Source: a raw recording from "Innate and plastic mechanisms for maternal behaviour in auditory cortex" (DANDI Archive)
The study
The authors image calcium in excitatory or inhibitory neurons of the auditory cortex of female mice while playing pure tones, recorded pup distress calls, or calls morphed to be faster or slower. They ask how much of the cortex's sensitivity to pup calls is innate, and how experience with pups and oxytocin shape it. Virgin females are imaged before and during co-housing with a mother and litter, and tested for pup retrieval.

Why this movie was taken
It is a baseline recording from a pup-naive virgin C57BL/6 female, before co-housing. Prototypical pup calls (with the most common interval between syllables; the session name lists 71b, j6a and 61f) were played, but sound times are not stored. In vivo two-photon imaging of a calcium indicator (type not recorded) in excitatory neurons; a cell brightens as calcium rises with firing. One grey panel, about 0.26 s per frame, 59.14 s, cut from the middle of a longer recording (raw frames 490-723 of 1227). Running mean of 3 frames (0.8 s) and light spatial smoothing blur brief events; fixed contrast, gamma 0.85; no motion or bleaching correction. Scale and depth unknown; the picture may be rotated or mirrored.

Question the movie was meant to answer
Do excitatory neurons in the auditory cortex of a pup-naive female change in calcium while prototypical pup calls are played, and if so which cells and when?

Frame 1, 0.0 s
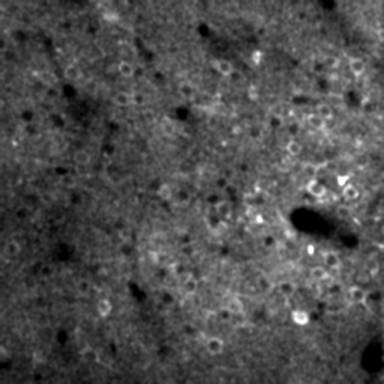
Excitatory neurons of the auditory cortex, in a living mouse, lie here in a felt of dendrites and axons, the neuropil. When thalamic and cortical inputs drive a neuron to spike, voltage-gated channels admit calcium, the indicator binds it and the cell brightens; pumps and buffers then clear the calcium, typically over a second or so, so each transient is a slow trace of a burst of firing. In other auditory cortex recordings responses to sound are sparse and vary from trial to trial. This female has no pup experience, so any response locked to the calls would reflect tuning present before co-housing, but without sound times a transient here cannot be assigned to a call.

At this moment most labelled neurons look quiet: they appear as thin rings, because the indicator fills the cytoplasm and is largely kept out of the nucleus. A few somata next to the large vessel are brighter, and several compact bodies are filled throughout. These may be firing, or may simply express more indicator, with calcium chronically high or indicator in the nucleus; one frame cannot tell. The large dark gaps are probably blood vessels, unlabelled inside and shadowing tissue below, while smaller dark spots are probably unlabelled cells or capillaries.

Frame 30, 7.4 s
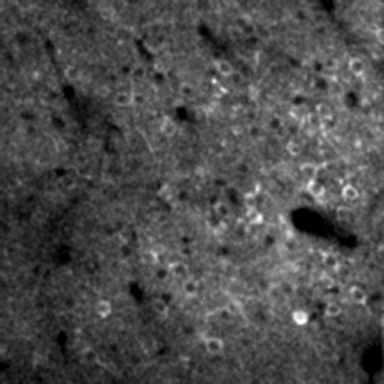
A few excitatory structures finish brief calcium transients while most of the population stays quiet. Two compact bodies flanking the large vessel, both very bright at the start, dip at 0.5 s, brighten again together at 1.0-1.3 s and are nearly gone by 2.0 s, while adjacent ringed neurons hold steady. Rising and falling in step on both sides of a vessel, they may be dendrites of one neuron, or of cells sharing input. Their loss argues against a focus shift and fits calcium being pumped out after spikes. Another body beyond the vessel is active from 0.5 to about 1.8 s, so it overlaps the pair but starts later, and a structure at the field edge beside it peaks at 0.5 s. The smallest are narrower than a ringed soma and may be dendrites or the edges of out-of-plane cells. At 7.4 s two small spots brighten in the upper tissue, possibly a dendrite becoming active.

This settles part of the earlier question: some filled bodies were active, but the large one below the vessel stays bright throughout, so probably has chronically high calcium or indicator. By 7.4 s some rings have vanished and others emerged as vessel outlines changed, so the brain has probably shifted slightly in depth, and the new spots could partly reflect that.

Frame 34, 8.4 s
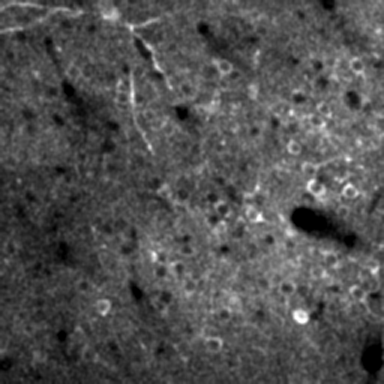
At least one excitatory neuron near the upper edge probably fires a burst, and calcium rises through much of its dendritic tree. Faint processes beside a small vessel strengthen from 7.7 s. A diffuse, soma-like body and branches on its other side follow, and by 8.2-8.4 s the branches stand out over long distances. Back-propagating spikes opening dendritic calcium channels would light connected branches together, though a dendritic calcium spike could too. The separate thin process below brightens at about the same time, so it may belong to this neuron and leave the plane between segments. The 0.8 s averaging stretches the rise, so no direction of spread can be read.

Depth also shifts again around 7.9 s: below the large vessel one ring fades while another emerges. Movement may therefore enhance the branches, but several were already faintly visible in place, favouring a real calcium rise. The two upper spots fade by 8.2 s, from calcium clearance or that shift. Bright rings beside the large vessel persist, so this is not population-wide activation.

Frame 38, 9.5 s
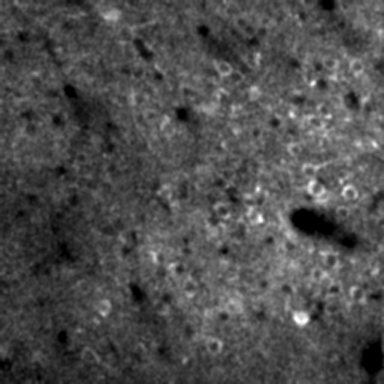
The active neuron near the upper edge is clearing its dendritic calcium. Its branches and the thin process below hold through 8.7 s, dim from 9.0 s and are only faint traces by 9.5 s. Their nearly shared decline supports one neuron, without proving it. The soma-like body fades much less, as expected if pumps empty thin dendrites faster, given their large surface for their volume, than a thick soma. The adjacent small vessel stays in view, so clearance probably explains most of the loss.

As that tree empties, at least three other small structures become active together. One at the field edge beyond the ringed neurons above the large vessel, one beside a dark, probably capillary spot and one between them all rise at 8.7 s, peak at 9.0-9.2 s and weaken by 9.5-9.7 s. All are narrower than a soma, so are probably dendrite segments, of one neuron or of cells sharing a brief input. Small depth shifts continue as faint rings come and go, but neighbouring bright rings stay steady, so activity remains sparse.

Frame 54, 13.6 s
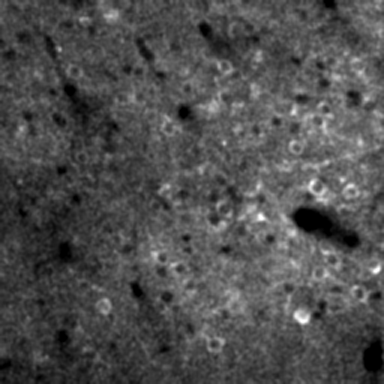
The neuron near the upper edge becomes active again about two seconds after its first event. By 10.2 s calcium has refilled the same branches and the thin processes below; it persists at 10.8 s, falls by 11.5 s and is largely gone from the branches by 12.3 s, while the soma-like body stays visible. The repeated joint rise and fall strengthens the case for one neuron with back-propagating spikes or dendritic calcium spikes, though the several strands below could include another cell's.

A second dendrite probably fills alongside it. A structure at the field edge beyond the large vessel flares by 10.0-10.5 s, and in the same moments a thin streak lights beside the persistently bright body; the two lie along one line and fade together by 11.0 s, so they are probably parts of one long dendrite. A compact body nearby flares with them and has faded by 11.5 s, but it flares again alone at 13.3-13.8 s, so it is probably a separate cell or process. Rings appear and vanish elsewhere at 13.6 s, so a depth shift may contribute to that second flare. Neighbouring bright rings do not join either event: activity stays sparse, and without sound times the repetition cannot be tied to calls.

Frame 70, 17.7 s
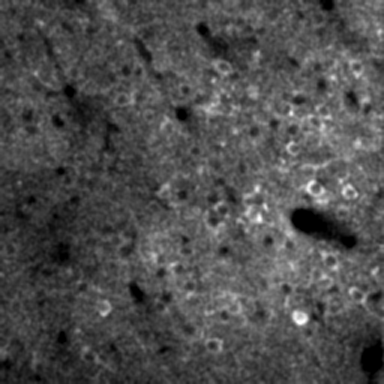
Several small excitatory structures have short calcium events while most neurons stay near baseline. The lower compact structure beyond the large vessel, flaring at 13.6 s, is already dimming by 14.3 s. By then two sharp spots near a small upper vessel are very bright, along with one at the upper edge. All three peak together at about 14.6 s and the two are gone by 15.6 s. Two more spots at the upper edge peak at 15.1-15.4 s, and another near them lights from 15.9 to 16.6 s. They are much smaller than ringed somata, so they are probably dendrites crossing the plane end-on; the simultaneous ones could be branches of one neuron or cells sharing input.

A long thin process above the large vessel stands out at 15.6 s and weakens later, while another below it shows at 15.6-16.4 s. Dendritic calcium may have risen, but the rings beside the vessel changed shape at 14.8 s and recovered by 15.6 s, so a depth shift is an equal candidate. A sharp spot in the cluster of cells near the vessel's blunt end lights from 17.4 s and is strong by 17.7 s while adjacent cells stay put, so it is probably another brief dendritic event rather than movement.

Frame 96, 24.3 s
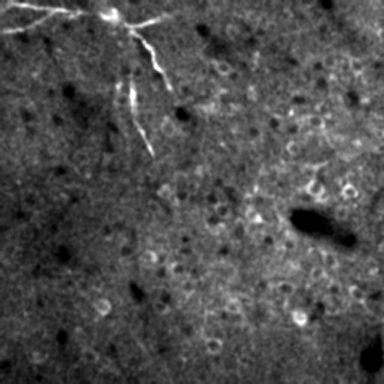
The neuron near the upper edge becomes strongly active after at least several quiet seconds. Its branches cannot be made out from 18.7 to 23.3 s, yet by 24.3 s calcium has filled the central body, the processes on both sides and the separate strands below, all far above the surrounding neuropil. Such a joint rise within about a second fits a burst of back-propagating spikes or a widespread dendritic calcium spike. The branches converge at or beside the body, which could be a soma or the top of an apical trunk dividing into its tuft. The strands below probably belong to the same cell, dipping out of plane in between.

In the quiet stretch before it, a different cell fires: a compact body nearly as wide as a soma, with short processes, brightens in the middle tissue from 21.0 s, peaks at 21.8 s and is almost dark by 22.8 s. Its neighbours hold steady, so calcium entry is more likely than movement.

A branch of the upper-edge neuron now lies where a small vessel was visible, so the depth has shifted somewhat. That vessel also shrank from view at 21.0 s without any branch lighting up, so movement alone is a poor explanation. Bright rings beside the large vessel do not join in: activity remains sparse, and its link to calls unknown.

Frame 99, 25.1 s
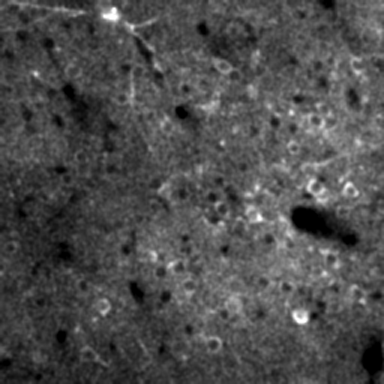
The neuron near the upper edge is losing dendritic calcium within about a second of its strong event, while its central body remains very bright. The parts near the body are brightest at 24.6 s, but the strands below and the far part of the downward branch have already begun to fall. By 24.8 s the fainter parallel strand has lost more than half its signal and by 25.1 s it is almost lost, with the other far segments down to about a quarter; the process on one side and the branch point keep more, and the body has barely dimmed. Calcium therefore clears first from the parts farthest from the body. Thin dendrites probably empty faster than the thick body, as suggested after the first event; in cortical layer 5 neurons, transients also rise and decay more slowly in the soma than in the dendrites (PMC6974354). A smaller calcium rise or weaker indicator signal in the far segments could also make them vanish first.

Clearance is not the whole story. The small vessel re-emerges along the branch's edge, and a long process above the large vessel reappears at 25.1 s, so the depth is shifting again and may carry some dendrites out of plane. The bright rings beside the large vessel still show no matching transient, so this remains one cell's event.

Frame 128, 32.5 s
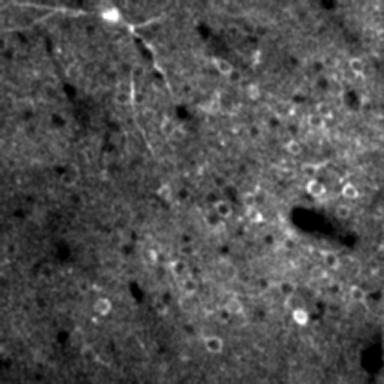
The neuron near the upper edge has entered a run of repeated events. Its branches empty by 26.4 s and its body is faint by 27.6 s, then calcium fills body, branches and the separate strands below by 28.7 s. It falls at 30.0 s, leaves the branches by 31.2 s, and refills the same tree by 32.5 s. With the event at 24.3 s, this makes three roughly 4 s apart. Regularly spaced sounds could pace them, but so could ongoing cortical activity. The body stays brighter at 31.2 s than at 27.6 s, so calcium probably had not fully cleared before the next burst.

The small vessel remains visible beside the branch whether the branch is dark or lit, making a depth shift an unlikely cause. The strands below join both events, strengthening the one-cell reading. A tiny spot by another upper vessel, probably a dendrite, flares only at 31.2 s. Bright rings beside the large vessel do not follow this rhythm.

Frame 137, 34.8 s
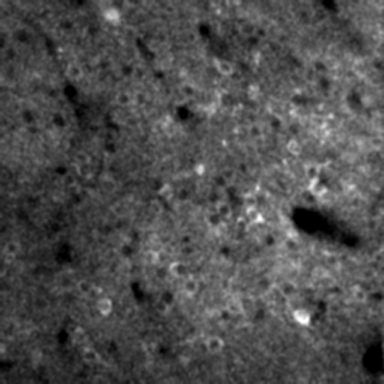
The neuron near the upper edge clears its dendritic calcium again after the last event, and this time the loss is quick. Its branches and the strands below are weaker at 32.8 s and gone by 33.3 s, while the body dims more gradually and remains visible at 34.8 s. The rings beside the large vessel hold their shape through 34.3 s, so the early loss is probably clearance rather than movement. No new event has begun by 34.8 s, which neither supports nor breaks the roughly 4 s spacing.

A separate structure, above the ring cluster beside the large vessel, becomes active once that tree is dark. It flares at 34.1 s from a faint spot, peaks around 34.3 s and is weaker by 34.8 s. It is narrower than a ringed soma, so it is probably a dendrite or the edge of an out-of-plane cell. A depth shift at 34.8 s, when one bright ring vanishes and its neighbour is distorted, may exaggerate its fading but comes too late to explain its rise.

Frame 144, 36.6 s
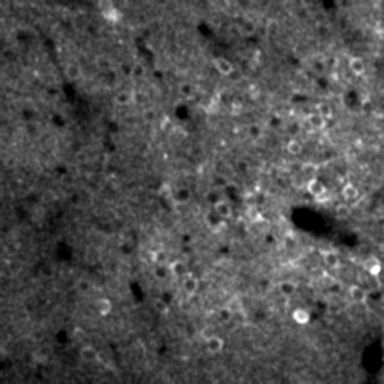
Much of the change in this interval comes from the brain moving back through the focal plane. Between 35.1 and 35.8 s the distorted cells beside the large vessel become clean rings again, while many rings elsewhere sharpen together. Long thin processes above the vessel emerge with them, then weaken slightly by 36.6 s, so they are probably dendrites re-entering the plane rather than a shared calcium event.

One compact body beyond the vessel's far end is a better case for activity. It is the body that flared near 1, 10 and 13.6 s: absent at 35.1 s, bright at 35.8 s and stronger still by 36.6 s, although the neighbouring rings have largely settled. Because it has been dark in between, a chronically bright cell moving into focus is unlikely, and calcium is probably accumulating during firing. The two tiny spots in the upper tissue that lit at 7.4 s return at 35.3 s; both times the tissue was displaced in the same direction, so movement may largely produce them. Another farther from the vessel, bright from 35.6 to 36.1 s, is more likely a brief dendritic event.

The neuron near the upper edge has not clearly refilled its branches by 36.6 s, about 4 s after its last event, which weakens the case for a regular rhythm.

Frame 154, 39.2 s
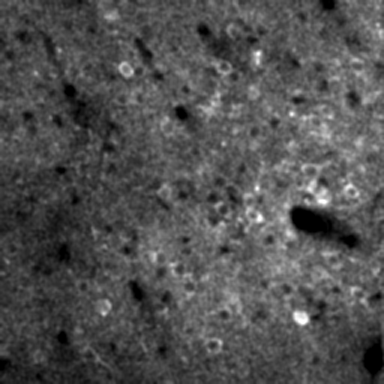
A ringed excitatory neuron beside a small upper vessel probably fires, giving the clearest transient so far in an identifiable cell body. It is hard to see at 36.6 s, forms a faint ring by 37.1 s, brightens through 37.9 s, stays strong through 38.7 s and is weaker at 39.2 s. Its centre stays darker, as expected if the indicator reports calcium mainly in cytoplasm. A depth change may have helped reveal it, but neighbours hold fairly steady as it brightens, favouring calcium influx.

The compact body beyond the large vessel's far end empties meanwhile, weakening by 37.9 s and gone by 38.4 s while the rings beside the vessel persist. That supports its earlier rise as a real transient.

The neuron near the upper edge remains without lit branches, now over 6 s after its last event, so the roughly 4 s rhythm has lapsed. Another upper structure flares at 39.2 s, but rings distort and vanish then, leaving movement a possible cause.

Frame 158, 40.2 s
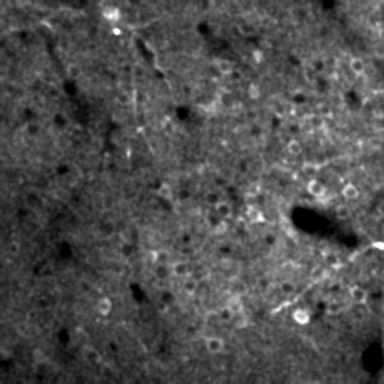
Two excitatory neurons probably fire almost together. The neuron near the upper edge refills its dendrites about 7 s after its last event: by 39.7 s the body, side branches and strands below are emerging, and they strengthen through 40.2 s. A sharp spot beside the body, already visible at 39.4 s, lights with them, but it stayed dark during the tree's stronger earlier events, so it is more likely a process of another cell.

Over the same period the long dendrite below the large vessel fills again. Its thick, very bright end at the field edge appears at 39.7 s, and by 39.9-40.2 s calcium marks its course toward the persistently bright body, much more completely than at 10.2-10.5 s. It probably belongs to a neuron outside the field. Both times it lit during an event of the upper-edge neuron, yet it stayed dark in that neuron's events at 24-33 s. Shared input, sound-driven or spontaneous, could recruit both cells, but so could chance.

The upper ringed neuron meanwhile fades steadily from 39.2 to 40.2 s. Its unlabelled nucleus was already visible as a dark disc before it fired, so the cell lies in the plane and its loss is probably calcium clearance. Movement also contributes elsewhere: the rings beside the vessel become clean by 39.9 s. The persistent body now shows a darker centre, so its nucleus is probably not fully filled with indicator.

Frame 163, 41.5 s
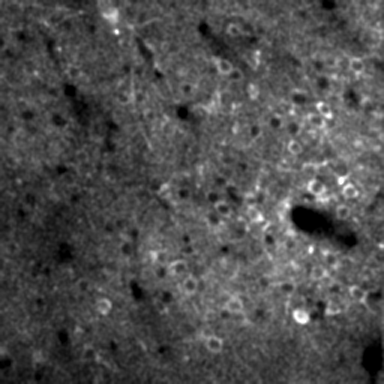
Both dendritic trees clear their calcium while other sites become active. The long dendrite below the large vessel fades from 40.5 s and is essentially lost by 41.0 s, but its thick end shrinks more slowly, to a small spot at 41.5 s. The neuron near the upper edge similarly loses most branch signal by 40.7-41.0 s while its body persists. The difference again fits faster clearance from thin processes. Faint branches and strands return at 41.2-41.5 s, from weak new calcium entry or refocusing.

The two compact structures flanking the large vessel, bright together at the start, light together again: one beside a bright ring above it and one below it rise from 41.0 s and are bright by 41.2 s. Their repeated match strengthens the idea that they are dendrites of one neuron, or of cells driven in common. A ringed neuron farther above brightens at 41.5 s, and a soma beside the persistent body emerges from 40.7 s and is clearly brighter by 41.5 s, both probably from firing. Other rings sharpen as a long process above the vessel partly disappears, so depth has shifted, but the neighbouring rings' steadiness favours real calcium entry.

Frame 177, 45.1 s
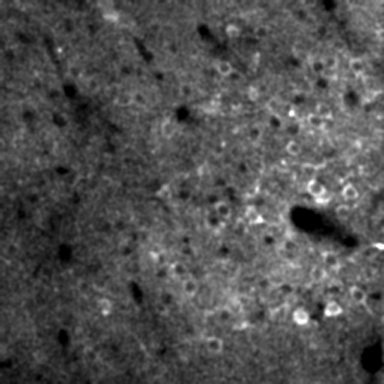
A ringed excitatory neuron above the large vessel completes a clear somatic calcium transient. Already rising at 41.5 s, it peaks near 42.0 s, stays bright through 43.3 s, drops sharply by 43.5-43.8 s and is barely recognisable by 44.5 s. Its dark centre and tapering end, probably the base of a dendrite, fit a neuron firing. Neighbouring rings stay fairly steady, though a depth shift may finish its disappearance. The compact structure by the vessel dims from 42.0 s and is gone by 42.5-42.8 s, so the two sites decay separately.

At 43.3 s several dendrites fill together: a branched one above the vessel, a long curving one that runs from a compact body at its blunt end, and those of the neuron near the upper edge, whose branches and strands strengthen at 43.5-44.0 s and vanish by 44.5 s. The body at the blunt end had already brightened at 41.2-42.0 s, so this is its second and larger rise. Shared input is possible, as is refocusing.

The soma beside the persistent body, already raised at 41.5 s, holds that level to 42.5 s, climbs to a plateau by 43.8 s and rises again at 45.1 s, probably accumulating calcium over repeated bursts. The thick end of the long dendrite at the field edge is bright again at 45.1 s, perhaps starting another event.

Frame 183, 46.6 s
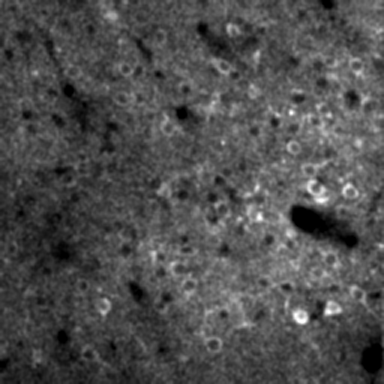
The long dendrite below the large vessel has another calcium event, weaker than the one at 40 s, and then clears. Its thick end at the field edge is brightest around 45.3-45.6 s, when thin stretches light both beside the vessel's tip and near the persistently bright body; the middle of its course barely stands out. The far stretch fades by 46.1 s and the thick end shrinks from 45.8 s and is almost gone by 46.6 s. Far and near parts rising together suggest the whole dendrite filled, with a smaller burst or a middle segment out of plane explaining the gap. A small elongated structure roughly in line with it, beyond the persistent body, peaks at 45.6-45.8 s and dims by 46.3 s; it may be a continuation or another cell's dendrite.

The soma beside the persistent body reaches its peak at 45.6-45.8 s, then dims by 46.6 s, consistent with slower clearance from a larger volume. Its darker centre supports a cytoplasmic calcium rise in a neuron.

From 46.1 s faint rings sharpen across the upper and left tissue while a small vessel blurs, so these neurons are probably moving into focus rather than firing together. The neuron near the upper edge keeps its branches dark.

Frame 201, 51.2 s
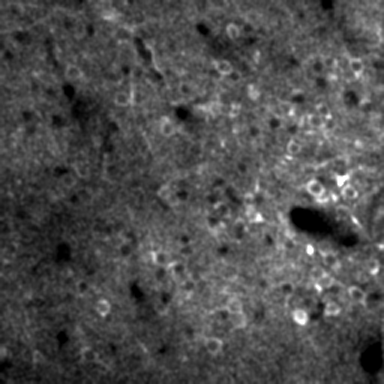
Many excitatory processes fill with calcium together at the end of a mostly quiet interval, the most widespread event so far. At 50.4 s only a few spots beyond the large vessel are lit, yet by 50.9-51.2 s compact structures above, below and beside the vessel are very bright, with a thin streak along its far flank. The brightest two are the pair flanking the vessel that lit together at the start and at 41.2 s; now several smaller sites around them join in step. Most lit sites are narrower than a soma, so they are probably dendrites cut by the plane, and their repeated match suggests that many belong to one neuron, though shared input to several could do the same. The neuron near the upper edge only begins to refill its branches and the strands below by 51.2 s. Calls or spontaneous activity could supply the drive. Most ringed somata do not brighten, so this is not whole-population firing. The rings beside the vessel become cleaner, so refocusing may exaggerate the event.

Earlier, the soma beside the persistent body keeps losing calcium until about 49 s, far more slowly than dendrites, although its changing outline suggests movement too. A thin process in the lower tissue flares at 46.9-47.4 s, and a small spot above the persistent body lights at 48.9-49.4 s, both probably brief dendritic events.

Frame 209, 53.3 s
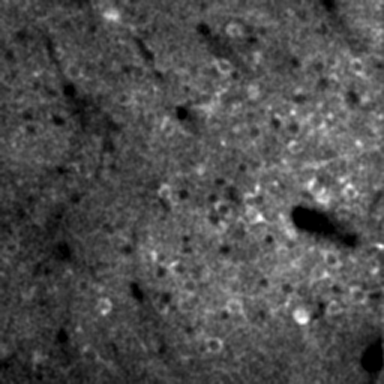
The widespread event peaks and then clears, with its parts following different time courses. The compact structures around the large vessel are already near maximum at 51.2-51.5 s, whereas the neuron near the upper edge reaches full brightness only around 51.5-52.0 s, filling body, side branches and both strands below. The two groups therefore probably belong to different cells recruited by overlapping input, though coincidence remains possible.

Clearance also differs. The streak along the vessel and the spot above the persistent body have lost more than half their signal by 52.0 s and are almost gone by 52.5 s. The larger spot below the vessel and the compact body above it are still bright at 52.5 s and shrink afterwards, probably because they are thicker or received more calcium. The upper neuron's branches weaken at 52.2 s and are essentially dark by 53.0 s, while its body stays bright, as after earlier events. As these sites empty, the thick end of the long dendrite at the field edge brightens again from 53.0 s, without its far stretch.

The rings beside the vessel hold their shape until 52.5 s, so most of this early loss is calcium removal. Their distortion at 53.0 s, as a long process emerges above them, marks a depth shift that may hasten the last fading.

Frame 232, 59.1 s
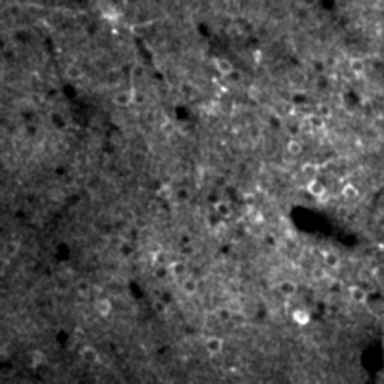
The neuron near the upper edge fires, clears and begins again. Calcium is only faint in its branches at 54.3 s, fills body, side branches and the strands below by 54.8 s, is already falling by 55.3 s, has left the branches by 56.3 s, and is refilling the tree at 59.1 s, more weakly. The small vessel beside the branch shows in lit and dark phases alike, favouring calcium entry over refocusing.

It is not alone: the pair of structures flanking the large vessel brightens again at 54.5-55.0 s, as it did just before the event near 52 s, so the two cells may share input. A pair of small spots near another upper vessel, probably dendrites, also lights at 54.5-55.0 s.

The spacing is now about 3 and then 4 s. Over the whole run the gaps have ranged from about 1.5 to 8 s, counting the weak refill near 41.5 s, so a steady 4 s rhythm is poorly supported; irregular calls or ongoing cortical activity would fit as well.

The two sharp upper spots of 7.4 and 35.3 s return at 59.1 s; because they recur with tissue displacement, movement may contribute. Rings beside the large vessel become clean by 55.3 s through refocusing, then stay steady: most somata do not join.

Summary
Excitatory neurons admit calcium when they spike or when their dendrites fire local calcium spikes, then pump it out within a second or so. Over this minute, activity was sparse and mostly staggered. The most active element was a branching cell near the upper edge. Its body, branches and distant strands filled together near 8.5, 10.8, 24.4, 29, 32.4, 40, 43.8, 52 and 54.8 s, more weakly near 41.5 s, and were refilling at 59.1 s; thin branches emptied before the thick body. A long dendrite below the large vessel filled near 10.4, 40 and 45.5 s. Two structures flanking that vessel lit together at 0-1.3, 41.2-41.7, 50.9-52.5 and 54.5-55.0 s. Clear transients in cell bodies came from a compact body in the middle tissue (21.2-22.3 s), a ringed neuron in the upper tissue (37.1-39.4 s), another above the vessel (41.5-43.5 s) and a soma beside the persistently bright body, which rose from about 41 s, peaked at 45.6 s and declined slowly. Many processes lit together at 51-52 s, yet most ringed somata stayed steady. Repeated small shifts, as at 34.8 s, made many other apparent changes unreliable.

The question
The movie answers partly. Some excitatory neurons of this pup-naive female do change in calcium during the session: the upper-edge neuron (24.4, 29, 32.4, 52 and 54.8 s are clearest), the middle-tissue body (21.8 s), the two ringed neurons (peaks near 38 and 42 s), the soma peaking at 45.6 s, and the dendrites active at 40.2 and 51.2 s. Most visible somata show no clear transient. The surrounding neuropil also brightens by about 3-4% near 8.7, 15.6, 29, 37, 39 and 45 s, out of step with the upper-edge neuron; this could be weak shared input, but vessel interiors brighten too, so stray light or movement cannot be excluded. Whether calls caused any of this cannot be said: sound times are missing, no silent period is identified, and blurring and depth shifts could hide or mimic weak responses. The movie therefore shows neither innate tuning to calls nor its absence.

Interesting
1. Two structures on opposite sides of the large vessel light together every time (0-1.3, 41.2, 51 and 54.5 s), joined at 51 s by several smaller sites. They also light together in another baseline recording of this field. They are probably dendrites of one neuron, but shared input is possible. Confidence: high for the synchrony, moderate for one cell. Test: a depth stack to trace connections.

2. The upper-edge neuron's separated strands light with its body, suggesting one tree with back-propagating or dendritic calcium spikes; sibling branches of one cortical tuft are similarly correlated in other work (PMC6974354). Its gaps run from about 1.5 to 8 s, so the apparent 4 s rhythm is not secure. Confidence: moderate for one cell, low for mechanism and rhythm. Test: fast multi-plane imaging with somatic recording, and the full recording aligned to sound times and compared with silence.

3. One body below the vessel stays bright throughout (0.0-59.1 s), and in another baseline recording of the same field, even when neighbours are quiet. It may have high resting calcium, excess indicator or poor health. Confidence: high that it persists, low on cause. Test: image a calcium-insensitive fluorophore alongside, measure indicator lifetime, and re-image over days.

